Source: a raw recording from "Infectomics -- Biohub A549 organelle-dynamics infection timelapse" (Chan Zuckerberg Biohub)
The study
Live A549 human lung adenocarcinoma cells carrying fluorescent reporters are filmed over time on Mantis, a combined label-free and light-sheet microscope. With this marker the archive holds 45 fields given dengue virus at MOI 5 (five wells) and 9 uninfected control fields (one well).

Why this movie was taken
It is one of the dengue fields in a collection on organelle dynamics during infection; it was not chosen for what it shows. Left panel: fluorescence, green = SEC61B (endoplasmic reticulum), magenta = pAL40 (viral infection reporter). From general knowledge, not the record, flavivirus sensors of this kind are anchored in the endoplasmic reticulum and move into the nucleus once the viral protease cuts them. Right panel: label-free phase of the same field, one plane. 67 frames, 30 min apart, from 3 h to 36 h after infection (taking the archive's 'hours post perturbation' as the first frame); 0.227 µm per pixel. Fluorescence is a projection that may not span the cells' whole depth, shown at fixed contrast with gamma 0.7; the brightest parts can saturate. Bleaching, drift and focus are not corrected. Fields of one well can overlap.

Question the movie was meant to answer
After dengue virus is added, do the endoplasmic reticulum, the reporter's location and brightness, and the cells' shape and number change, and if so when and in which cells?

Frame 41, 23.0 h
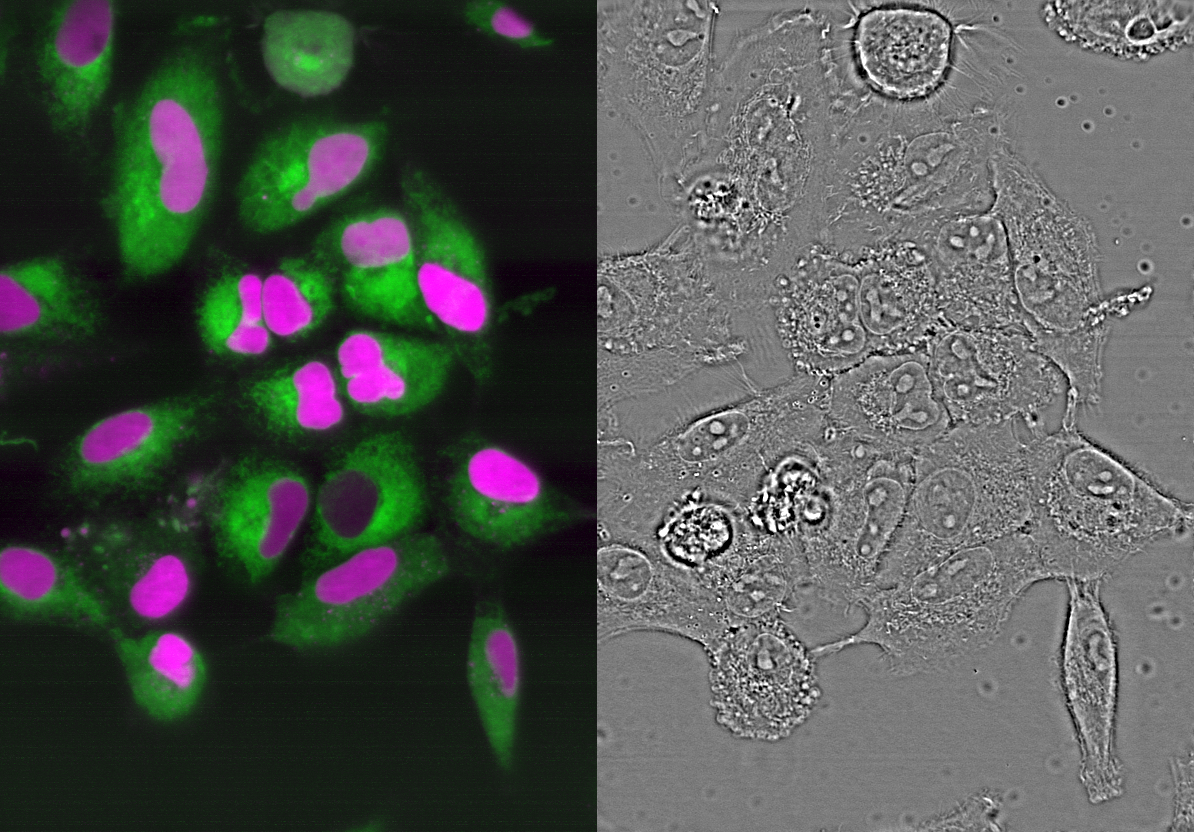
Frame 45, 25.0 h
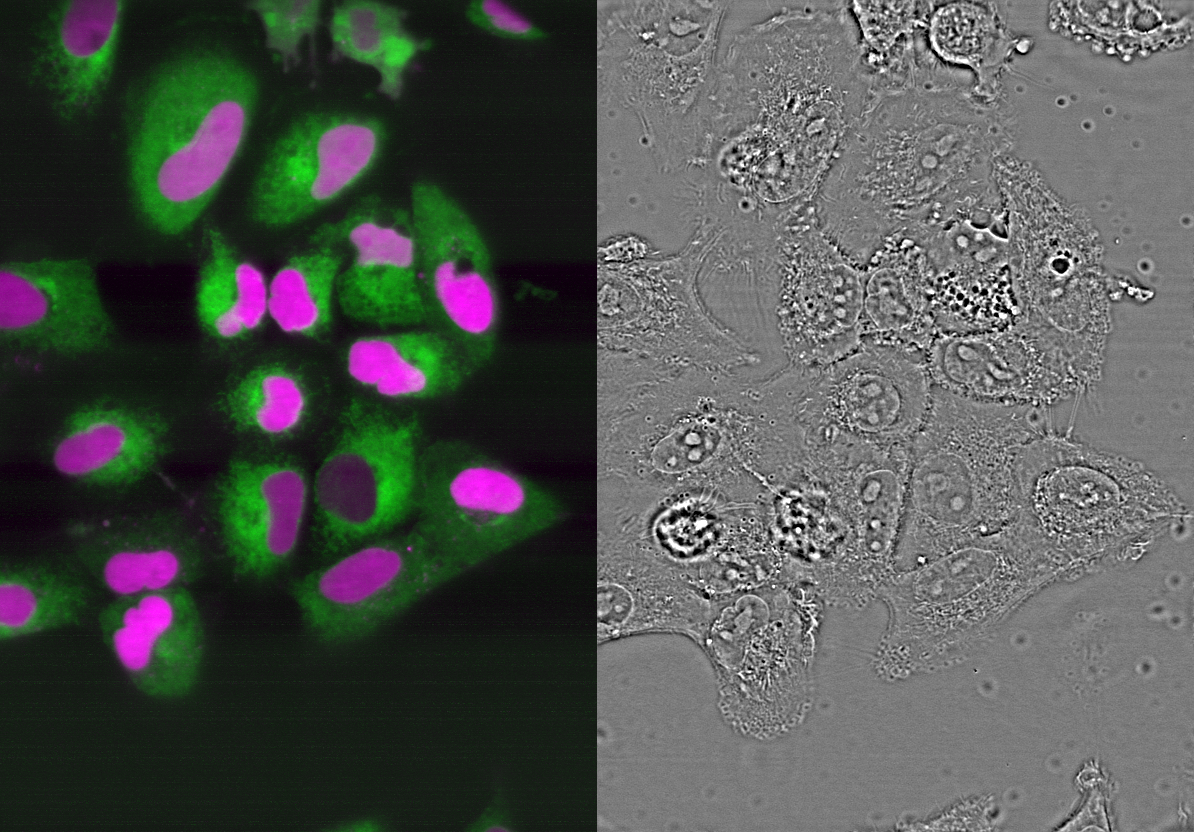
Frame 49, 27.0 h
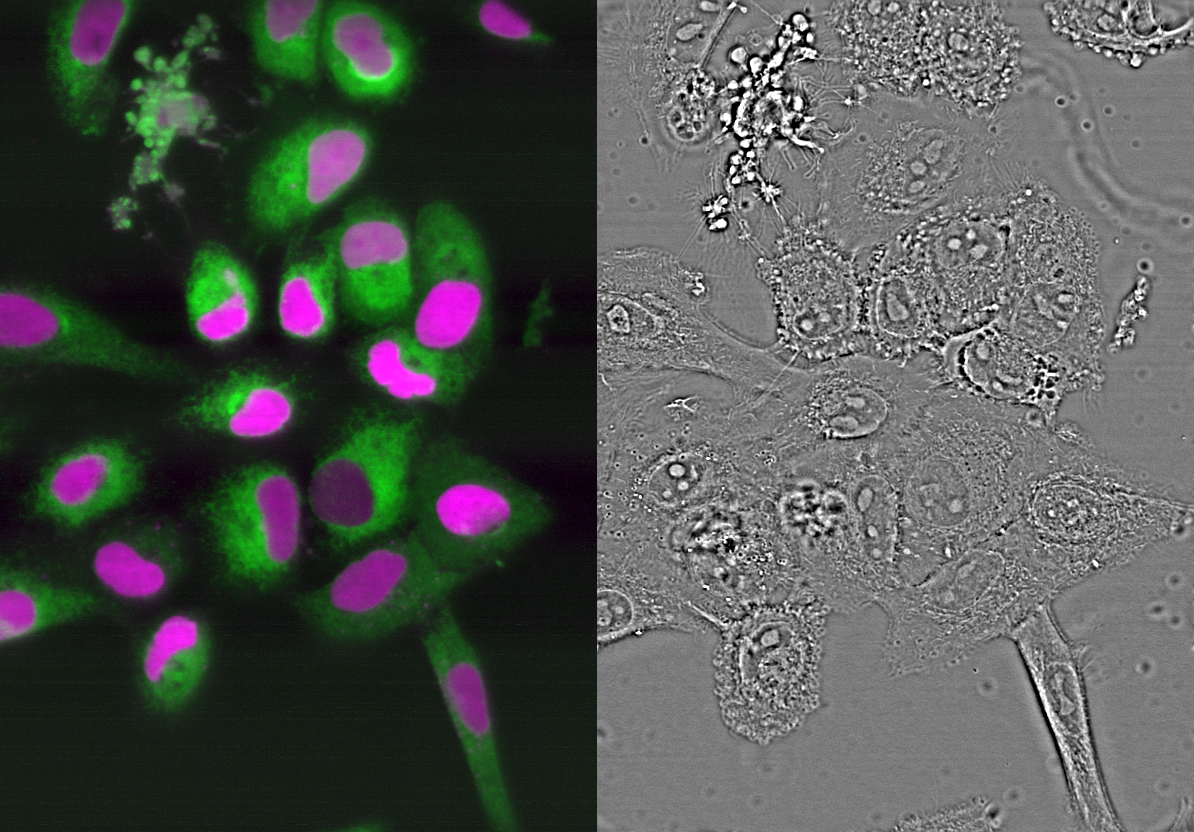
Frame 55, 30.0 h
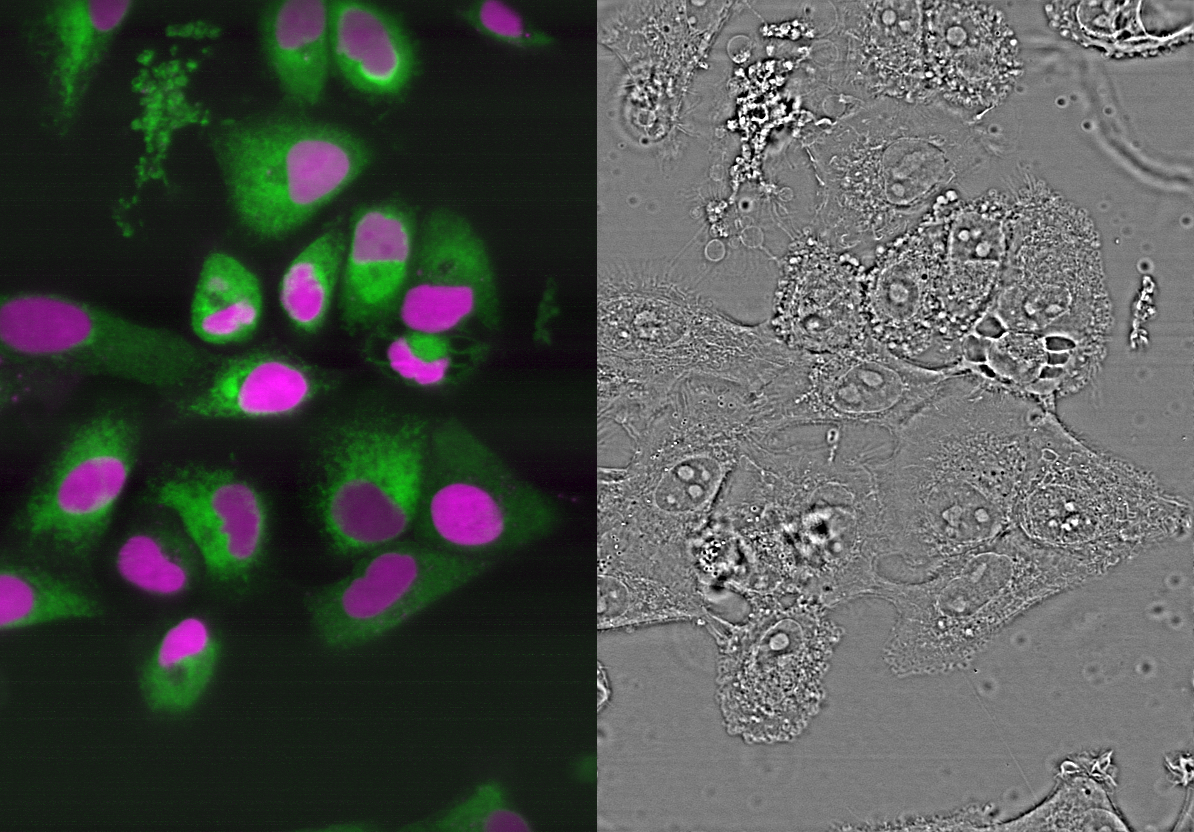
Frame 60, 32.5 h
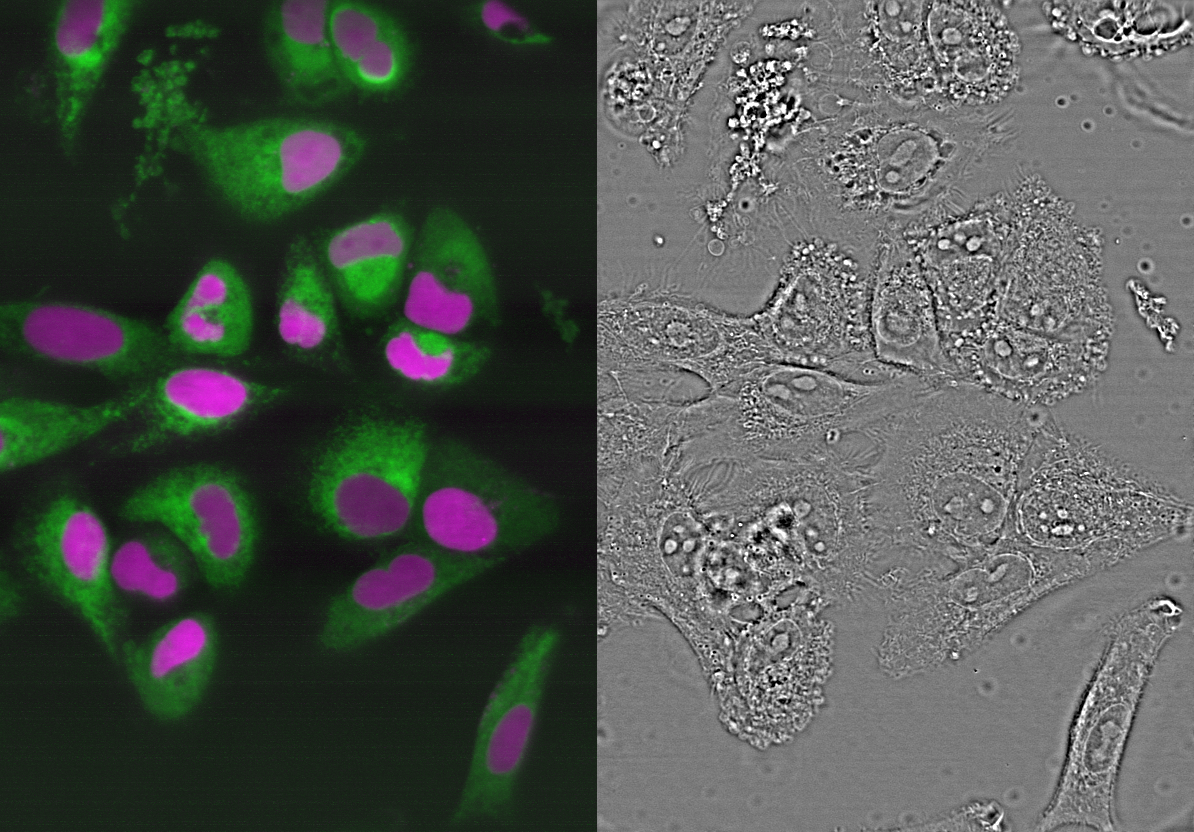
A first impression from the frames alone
Extreme vacuolation that reverses within hours, leaving a dense ER patch in a curved nucleus. Clear compartments fill the cell edge by 28.0 h with SEC61B left as thin septa, peak near 29 h, recede by 30 h and are gone by 31 h. The cell respreads, keeps strong nuclear pAL40 and stays alive to 36 h. Cytoplasmic vacuolation in flavivirus-infected cells is usually discussed as a route to paraptosis-like death, so visible recovery is unusual. SEC61B septa could be walls of dilated ER or ER squeezed between swollen endolysosomes or macropinosomes. The frames do not identify the membrane.

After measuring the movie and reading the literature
Some dengue-infected cells vacuolate, then clear the vacuoles
Late in dengue infection, nine lung cells that I picked out by eye filled with clear compartments, and five of them were seen to empty completely within about two to five and a half hours, although one of those five then died within an hour.

Not tested first: no endosomal or luminal ER marker exists here, all controls come from one well, and no automatic detector separated foam from dying cells. Cause and mechanism are therefore open.

The event itself is real. In the A3 movie a strongly reporter-positive cell starts to form clear compartments at 26.5 h, is foamy at 27-30 h and has none at 31 h. Dark area in its box rose from 14 to 67 um2 and fell to 17, within the earlier background range. SEC61B forms thin walls by eye, though an automatic hole test did not beat its null. The reporter-marked nuclear area roughly halved and partly rebounded, then fell again as the reporter dimmed; lasting recovery of the nucleus is not shown. The dense ER patch and curved nucleus were there beforehand, so the episode did not leave them.

I counted nine foamy cells in three dengue fields, picked by eye. Five cleared completely in consecutive views: two here and three in A4. Two nearly cleared, one in A4 and one in B4; two in B4 were unresolved at the end. Of the five, three were alive at or near the end, one blebbed within an hour, and one was not followed reliably; a dead cell later lies near its place. Clearing is thus not the same as survival, and cells that died while vacuolated may be missed.

Three control fields showed no foam at sampled frames, but sampling every 2-5 h could miss a short episode. One uninfected cell made and lost a small juxtanuclear group of similar vacuoles, which weakens a virus-specific reading.

Projection could blur the walls and hide vacuoles above or below, and it cannot tell ER-lined from ER-surrounded compartments. The phase panel is one plane, so a vacuole leaving that plane would look lost; but phase and projected fluorescence change together, and neighbours change at different times, so display or projection did not create the episode. Thirty-minute sampling hides the final emptying.

Swollen endolysosomes or macropinosomes are only slightly favoured over dilated ER. The nearest opened work is transient endolysosomal vacuolation by BK polyomavirus; Zika vacuolation is known and read as paraptosis-like. The main Zika paper was not opened. What remains new is the live, cell-by-cell clearing in dengue-infected fields: a new case of a known kind.

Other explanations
1) Dilated ER, as described for Zika (about 40%). For: SEC61B on walls and contact with the nuclear rim; known flavivirus ER vacuoles; SEC61B is a membrane marker, so an ER lumen would also look dark. Against: dense ER patch persists; not decisive. Test needed: luminal ER marker, LAMP1, dextran, EM; none available.
2) Virus-independent stress or phototoxic vacuolation (about 25-30%). For: control cell in A2_001002; neighbour A resembles it. Against: foam 0 of 3 control fields.
3) Local trigger from dying neighbours, as around lysed BKPyV cells. B then C, and the A4 pair, fit; no spatial test run.
4) Early stage of death: 1 of 5 cleared cells died within an hour; a second may have. Delayed death after film end is untested.
5) Focus or depth change (under 5%): structures appear in phase and fluorescence, and adjacent cells change at different times.

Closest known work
Nearest opened: PMC11581322 (passages), transient endo-/lysosomal vacuolation by BK polyomavirus in renal cells, ER marker between the vacuoles, focal around lysed cells. Same: transient, clustered. Differs: virus family, cell type, timing; mostly early after massive uptake. Nearest in the virus family, opened: PMC7508361 (passages), Zika myoblasts, strong vacuolation at 48 h by EM, read as paraptosis-like; PMC9555206 (passages), Zika neural progenitors, 217 of 247 infected cells vacuole-positive, reduced by heparin. Neither passage set describes spontaneous clearing. NOT opened: Monel 2017 (PMC5470047), Zika massive vacuolation and paraptosis-like death, seen only as a citation; the key prior work and it may describe reversal. PMC8121593 (abstract only): dengue-exposed monocytes vacuolate. PMC9640912 (keyword look only): live ER in dengue infection, no match for vacuole terms. PMC10803372 (abstract only): rapid, reversible drug-induced vacuolation. Left as new: single-cell live record of spontaneous clearing in 5 counted cells in dengue-infected A549 fields.

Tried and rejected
Missing or failed tests: (a) automatic frequency: a stricter window screen found real foam (main frame 55, A4 frames 53 and 56) but control A2_002002 scored as high from what look like refractile rounded cells and debris (max 42.4 versus main 40.7 um2); late frames above 25 um2 were 16, 12, 24 in dengue and 0, 2, 7 in controls, with dying cells mixed in, so no rate is claimed (first version a check also nonspecific). (b) SEC61B hole test: no separation from null. (c) Red channel on septa: too faint. (d) Control frames were viewed every 2-5 h, so a 2 h episode could be missed; only the nonspecific screen covered all frames. One flagged granular cell in A2_002002 (frame 14) was not zoomed. (e) Membrane markers, perturbation, other control wells and distance-to-dying-cell statistics: not available or not run. The census was not exhaustive, and cells that vacuolated and died directly may be under-counted.

